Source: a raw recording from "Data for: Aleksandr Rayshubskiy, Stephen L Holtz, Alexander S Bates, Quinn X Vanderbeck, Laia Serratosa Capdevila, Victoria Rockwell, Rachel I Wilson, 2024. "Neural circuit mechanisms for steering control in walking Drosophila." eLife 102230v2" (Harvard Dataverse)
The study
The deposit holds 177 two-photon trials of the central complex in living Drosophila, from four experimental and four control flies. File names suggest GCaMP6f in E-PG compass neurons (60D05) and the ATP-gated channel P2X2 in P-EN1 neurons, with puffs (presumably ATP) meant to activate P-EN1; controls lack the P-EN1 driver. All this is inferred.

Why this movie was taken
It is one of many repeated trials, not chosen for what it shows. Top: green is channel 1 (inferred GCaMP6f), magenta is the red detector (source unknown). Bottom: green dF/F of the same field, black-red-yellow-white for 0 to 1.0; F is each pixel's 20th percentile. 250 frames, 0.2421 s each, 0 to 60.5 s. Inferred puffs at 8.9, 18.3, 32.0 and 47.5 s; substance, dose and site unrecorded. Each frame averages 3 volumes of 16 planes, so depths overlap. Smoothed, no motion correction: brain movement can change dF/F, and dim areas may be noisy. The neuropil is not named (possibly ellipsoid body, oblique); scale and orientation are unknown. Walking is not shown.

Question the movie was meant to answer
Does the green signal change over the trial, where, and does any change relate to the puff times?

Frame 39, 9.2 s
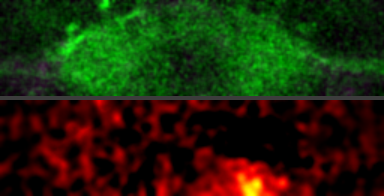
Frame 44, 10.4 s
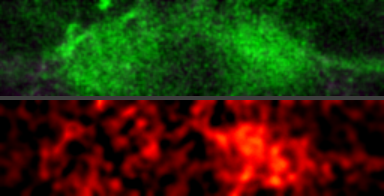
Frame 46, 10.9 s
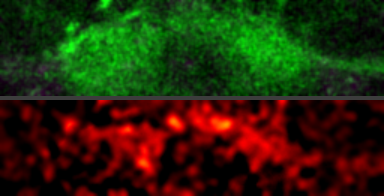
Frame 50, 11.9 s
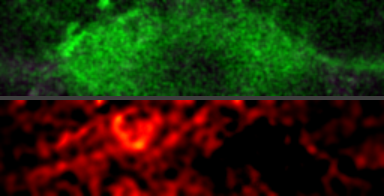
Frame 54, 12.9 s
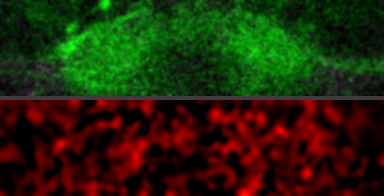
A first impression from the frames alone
Pulses send E-PG activity to one fixed place rather than displacing it by a fixed step. The same flank edge lights up at 9.2, 19.0, 32.3 to 32.8 and 48.1 to 48.4 s. Just beforehand, activity lay across the crown (8.7 s), flared on the shoulder (18.2 s), or was weak and patchy (32.1 and 47.6 s). In other work P-EN input is offset around the ring, so driving one side would be expected to rotate a bump by an amount that depends on where it starts. A fixed endpoint fits local drive to a few columns near the pipette, and suggests a reset of the network rather than a turning signal. A repeated behavioural response is the main alternative.

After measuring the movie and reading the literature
Puffs send the fly's compass to one place
In one fly, all 15 chemical puffs onto turn-signalling neurons were followed by compass activity at the same spot, including 9 that began elsewhere, and the source paper's authors had already noted that the activity tends to jump to the same place.

Tests that could not be run come first: walking is not supplied, the pipette was not moved within these movies, true ring angle is lost to cropping and depth averaging, and independence from starting position could be tested in one fly only.

In Drosophila the heading estimate is a bump of E-PG activity around the ellipsoid body, and P-EN1 neurons push it round as the fly turns. Here P-EN1 cells were made ATP-sensitive and puffed. The first reader saw activity arrive at one flank each time.

That is real. In the main movie the flank rises after 4 of 4 pulses, by 1.03 dF/F against 0.15 at random times, above anything seen there between puffs. But only 2 of these 4 began with the maximum elsewhere, so this movie alone barely separates a reset from a shift. Two more trials of the same fly give 15 puffs: 15 of 15 land in the same place, including 9 of 9 that began elsewhere. Landing varies by 3.3 px along the field edge and does not depend on start; sham times show clear carry-over (slope 0.67). The old place dims in 8 of 9. The 9 starts fall in just three sectors, six of them in one.

Fly 23 also lands at one place, its own (3 of 3), but all its puffs began in nearly the same place and the old activity dimmed in only 1 of 3. One driverless control movie shows no puff-locked change over 6 puffs.

Could the processing have made this? Depth averaging and the 20th-percentile baseline are the same for puff and sham times, which differ. Main-movie shift is sub-pixel and saturation negligible. Cropping does clip the endpoint angle and hides the far side of the ring, but not movement along the edge.

The likely cause is ordinary: a pipette at one site in the protocerebral bridge, generally near glomerulus 4, excites the same P-EN1 columns each time, and these drive E-PG cells at one ring position. Which columns were driven is inferred. A fixed endpoint does not show that P-EN1 input is not a turning signal; the authors treat the jump as a fictive turn.

The authors already report it: 'the bump tended to jump to the same location in every trial', and they timed puffs by hand to exploit this, so starts are not random. What I add is a slope in one fly. The finding is confirmed, ordinary and in the source paper.

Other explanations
1. Fixed-step rotation (about 3%): against it, starts at 200, 80 and 40 deg all land at x 252-260, and activity already at the endpoint stays there in 6 of 6. For it, there are few distinct starts, the ring is cropped, and puffs were hand-timed.
2. Local activity added without moving the bump (about 15% as part of the account; not exclusive with the best one): fly 23 old place undimmed in 2 of 3. Against it, the old place dims in 8 of 9 in fly 22.
3. Stereotyped behavioural turn (3%): a fixed turn would give a fixed step, and the one control movie lacks it. Not directly testable, as walking is not supplied.
4. Motion or focus (under 2% in the main movie): mean shift at most 0.7 px. The fly 23 puff at 53.2 s does carry about 4 px of movement.
5. Cropping makes endpoints look alike (5% as the major cause): it clips angle, but landing x along the edge is free to vary and has SD 3.3 px, and differs between flies.
6. Nonspecific ATP or pressure effect (under 2%): none in 6 control puffs of one movie; the paper's controls agree.

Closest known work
Nearest opened: PMC12279373, the source paper (passages). Same deposit; it states the same landing place. Left as new: only a slope and landing spread for one fly.
PMC5440168, Turner-Evans 2017 (opened around search words): P-EN turn responses and connectivity to compass neurons; no P2X2 puffs in the passages found.
PMC10881397, Westeinde 2024 (opened around search words): P2X2 and ATP in the bridge, but in PFL2 cells.
Green 2017 and 2019, cited by the source: not returned by searches, and two ids recalled from memory were not in the collection, so a lead only.
PMC10881393 and PMC5529380: abstracts only.

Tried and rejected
Run: random-time null, any-sector control test, sham slope as positive control, rigid shift, duplicate frames, saturation, puff-free maxima, slope restricted to puffs that began away, dimming at the old place, landing x along the field edge. Could not be run: true ring angle (16 planes collapsed, ring cropped), walking, pipette moves, more flies (5-movie limit). Fly 23's centroid slope (-0.37 +- 0.59, n=3) is uninformative.

